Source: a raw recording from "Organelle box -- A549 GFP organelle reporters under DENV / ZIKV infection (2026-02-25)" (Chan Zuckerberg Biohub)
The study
Live A549 human lung adenocarcinoma cells, each well carrying one GFP-tagged organelle marker, were imaged in 3D every 6 h on a spinning-disk confocal, in two uninfected wells, one Dengue-virus well and one Zika-virus well per marker. For this marker there are 17 uninfected, 9 Dengue and 9 Zika fields.

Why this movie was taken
It is one uninfected control field (well A4), for comparison with the infected wells; it was not chosen for what it shows. Left: GFP-tagged ATP1B3, a plasma membrane marker, as a maximum projection that may not span the whole cell depth (gamma 0.7, fixed contrast; the brightest parts can saturate). Right: label-free phase reconstructed from brightfield, one plane. Scale 0.352 µm per pixel. There are only 4 frames, at 0, 6, 12 and 18 h after the first; filming began a few hours after virus was added to the infected wells. Cells can move, divide or detach unseen between frames. No correction for bleaching, drift or focus was added, and no nuclear or infection channel is shown. Fields of one well may overlap and are not independent replicates.

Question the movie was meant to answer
Without virus, do the distribution and brightness of the ATP1B3 signal, and the shape, number and arrangement of the cells, change over 18 h, and if so how?

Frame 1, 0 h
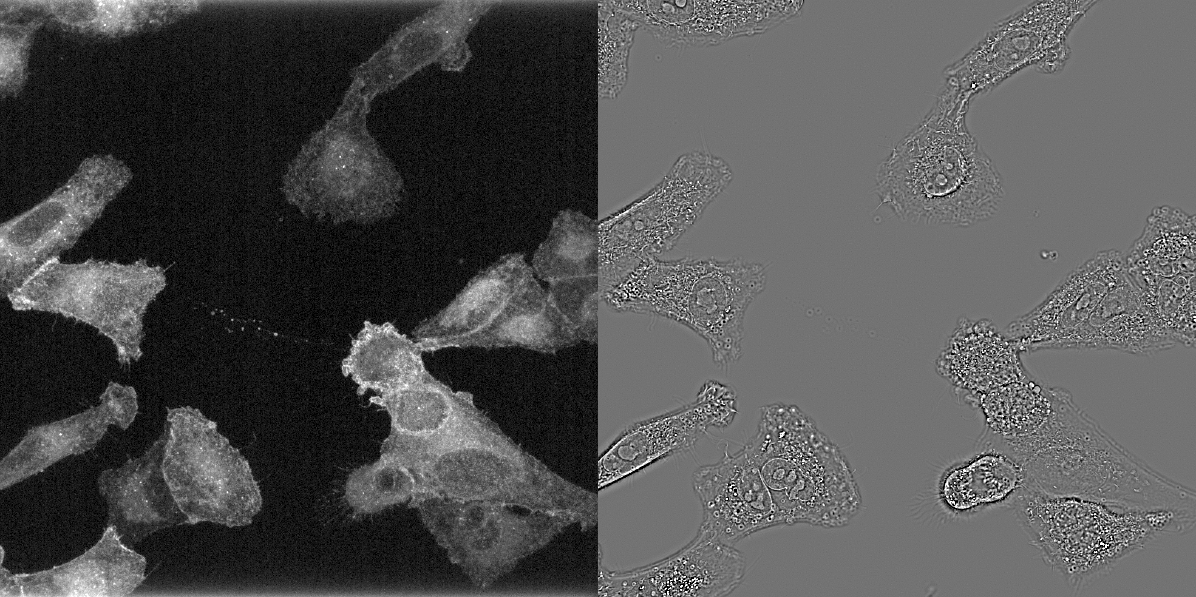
These A549 cells, a lung epithelial cancer line, carry GFP on ATP1B3, the β3 subunit of the Na,K-ATPase. In other work, β subunits chaperone the catalytic α subunit and bring it to the surface [PMC8192048]; there the pump exports three Na⁺ for two imported K⁺, sustaining the gradients behind cell volume and membrane potential. GFP reports where β3 sits, not pumping. Dengue and Zika viruses remodel the ER, where this protein is made, so this uninfected field shows how much the marker and the cells change without virus.

The cells are sparse, covering about a third of the field in small groups with open substrate between them, and most are spread or elongated. ATP1B3 marks their ruffled margins and fine protrusions, and is stronger along several contacts, where two membranes probably add together. Intracellular haze and puncta probably combine surface membrane seen in projection with Golgi and endosomal pools. Brightness already differs between neighbours, through expression or cell thickness.

A beaded trail of ATP1B3 leads away from the bright, ruffled cell of the central cluster, probably membrane left on retraction fibres by a migrating cell, though a thin intercellular bridge is possible. Below it, a compact, slightly waisted cell with a strong phase rim and radiating fibres is probably dividing: inside it, a comb of dense, rod-like bodies faces a granular mass across a clear zone, as separating chromosomes do in anaphase. Without a DNA marker this is likely rather than certain.

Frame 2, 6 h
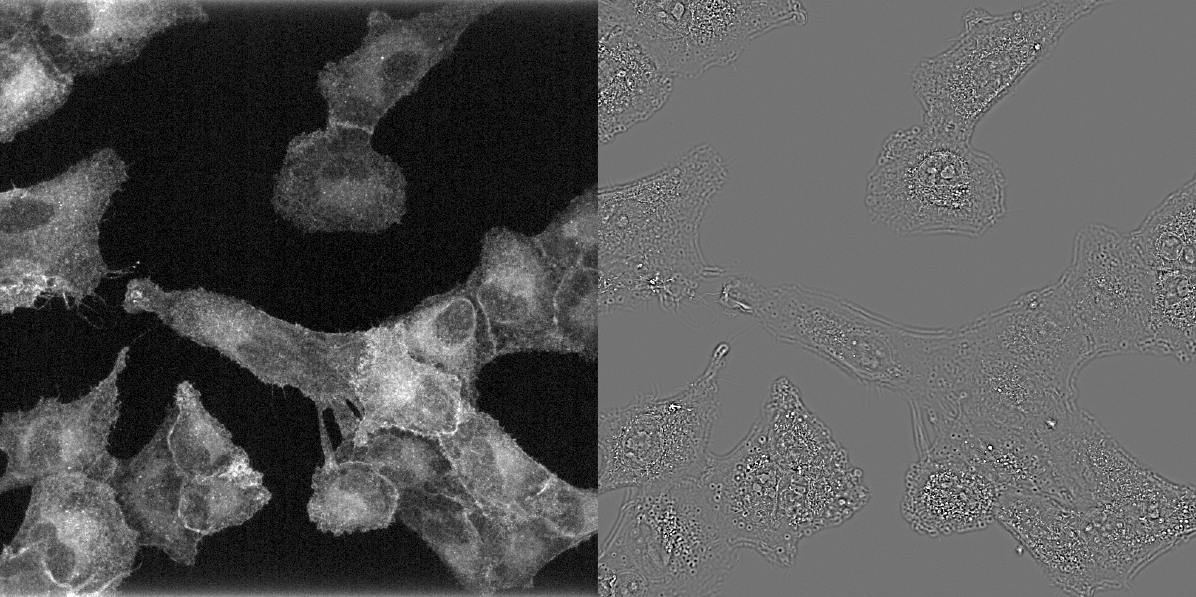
Without virus, the cells have moved, spread and made new contacts, closing some of the gaps; they now cover about half the field, up from a third. A long cell now reaches from the central cluster almost to the left-hand group, along the former course of the beaded trail. It may be the ruffled cell after extending and thinning, but it is clearly dimmer than that cell was, and the bright cell at its rear fits as well; 6 h is too long to be sure. Thin strands joining its rear to a neighbour are probably membrane stretched as they pull apart.

In the lower-left pair, the brighter cell's place is now held by two cells sharing an ATP1B3-rich contact and a ruffled edge. They are probably daughters of an unseen division, though a cell could have moved in. The compact cell's strong phase rim is gone, and a ruffled, flatter cell sits there among close neighbours. That fits division followed by re-spreading, but I cannot say which neighbour would be the sister.

ATP1B3 still marks margins and now outlines more contacts, including one between the upper pair, with no clear overall brightening or loss: the typical signal per covered area rises by less than a tenth. Its redistribution follows cell shape and contact.

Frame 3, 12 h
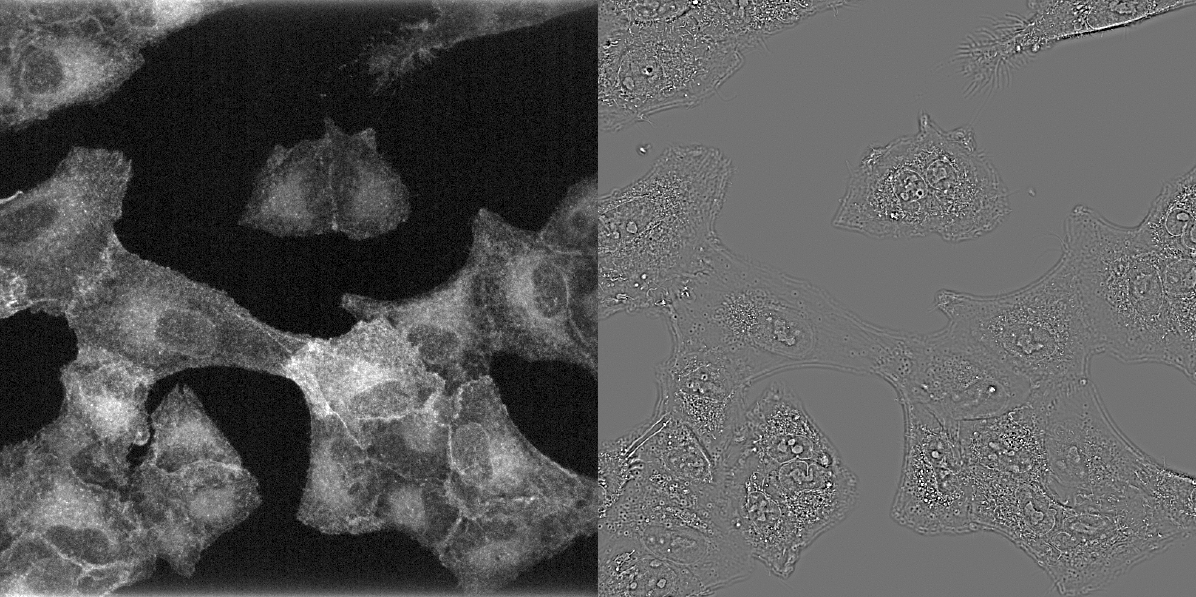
Without virus, the cells have joined into a more continuous network while still moving and probably dividing. The long cell has broadened and now meets the left-hand group along a ragged, ATP1B3-rich border, while the lower-left cells reach up to join it. Two separate groups are thus bridged to the central cluster, and the smooth, concave edges around the remaining gaps suggest cells under tension between adhesions. The thin strands at its rear are gone.

The upper pair has changed partners. Two similar cells now share a straight contact where the broad lower cell sat, probably its daughters. The elongated upper cell has probably crawled off: a cell at the field's top edge trails feathery retraction fibres toward them. Re-arrangement of the original two cells is possible.

The lower-left pair keeps its shared contact, but its ruffled patch has faded. ATP1B3 shows no obvious overall change; it is brightest in one cell of the central cluster, where overlapping membranes probably contribute.

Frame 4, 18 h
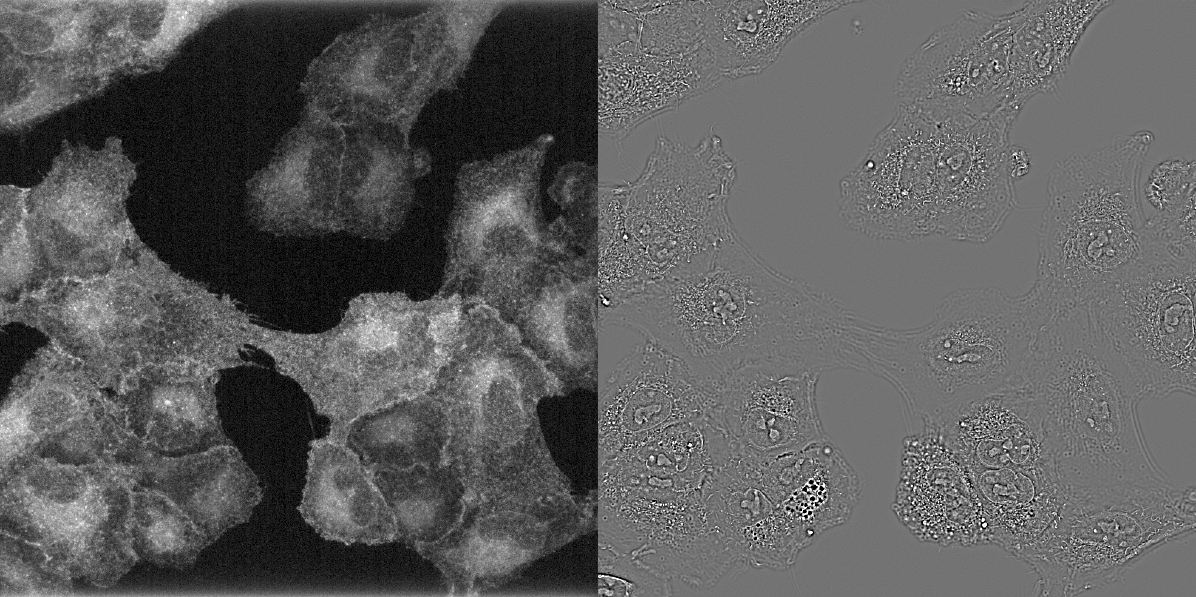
Without virus, the cells keep spreading and now cover about two thirds of the field, though the gap between the central and lower-left cells has barely shrunk. The upper cell of the lower-left pair now borders the long cell along an ATP1B3-rich contact, while its seam with its partner, bright at 12 h, has dimmed by about half and runs beside a thin dark cleft. Both cells are dimmer there, so thinning may explain this as well as a looser contact. The brightest central cell has broadened and dimmed, probably as membrane overlap thinned. Its bridge to the long cell has small holes and thin strands, suggesting membrane pulled between adhesions.

At the top, two cells now touch the paired cells. The cell that trailed fibres at 12 h probably came back, perhaps after dividing, so its feathery end did not mark lasting departure.

The lower cell of that lower-left pair holds a cluster of round, phase-dark bodies, about 1 to 2 µm across, without ATP1B3 rims. Nucleoli in the same plane are bright, as dense material should be, so dilute vacuoles fit better than lipid droplets, although focus can invert the contrast. A rounded, granular, dim cell is cut off at the right edge; too little shows to say more. Such features in an uninfected well cannot by themselves be signs of infection.

Over 18 h, spreading, migration and probable division rearranged this field. ATP1B3 stayed at margins, contacts and perinuclear pools, with local brightness changes but no overall trend.

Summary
ATP1B3, the Na,K-ATPase β3 subunit, marks the membranes of these A549 cells and, as haze and puncta, probably some Golgi and endosomal pools too. It reports where the protein sits, not pump activity.

At 0 h the cells formed small, separate groups with ruffled margins. One central cell had a beaded trail of ATP1B3 leading from it, and a compact cell below it was probably in anaphase. By 6 h a long cell spanned much of the gap along the trail's course, the compact cell's place held flatter cells and more contacts carried the marker. By 12 h the long cell had joined the left-hand group, and a pair of probable daughters occupied the place of one broad upper cell. By 18 h two cells touched that pair, and the long and lower-left cells shared longer borders.

Migration, spreading and division thus built a more continuous but still gapped layer. Only one probable mitosis was caught, and no cell was followed continuously, so lineages are inferred.

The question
The movie answers this partly. Arrangement and shape clearly change: cells cover about 32, 48, 54 and 65% of the field at successive time points, separate groups at 0 h are largely bridged by 12 h, and many cells broaden. Cell number probably rises, as where the upper pair becomes four at 18 h, but entry from outside the field could contribute.

ATP1B3 remains at margins, contacts and around nuclei in all four frames. It outlines more contacts as these form, and single cells or patches brighten and dim. The typical signal per covered area stays within about 10% of its starting value, so the field's total rises nearly twofold with cell area rather than through brighter cells. Three other uninfected fields also filled in; their typical signal ranged from unchanged to about a quarter lower by 18 h. A fall of that size alone would therefore not indicate infection. Projection and cell thickness limit these figures, and four fields cannot establish the full uninfected range or any difference from infection.

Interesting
First, the brighter beads of the trail at 0 h all lie on ground the long cell covers by 6 h. In other work, epithelial cells leave long-lived footprints that attract them back [PMC8257581], and beaded retraction fibres can carry migrasomes [PMC9786993]. Here the cell is broad, so the match may be chance, and the trail may be a stretched bridge. Confidence in guidance is low; imaging every few minutes, with trails removed or added, would test it.

Second, one lower-left cell at 18 h holds clustered phase-dark bodies, typically just over 1 µm across, without ATP1B3 rims. Lipid droplets are dense and should look bright in focus, as nucleoli do here, so vacuoles are somewhat more likely; focus could reverse this. Another field of the same uninfected well has a less regular dark cluster at 12 and 18 h. I am confident they are there but not what they are; neutral-lipid and lysosomal dyes would separate these. This matters because dengue virus increases lipid droplets in other cells [PMC2760139].

Third, the broad upper cell is dim at 0 and 6 h, and its probable daughters have almost the same signal at 12 and 18 h, little more than half the field's typical value throughout. Expression level may be inherited, or these cells may simply be thinner. Confidence in the steady dimness is good, in inheritance low to moderate; lineage tracking with a volume dye and whole-depth GFP measurement would tell.

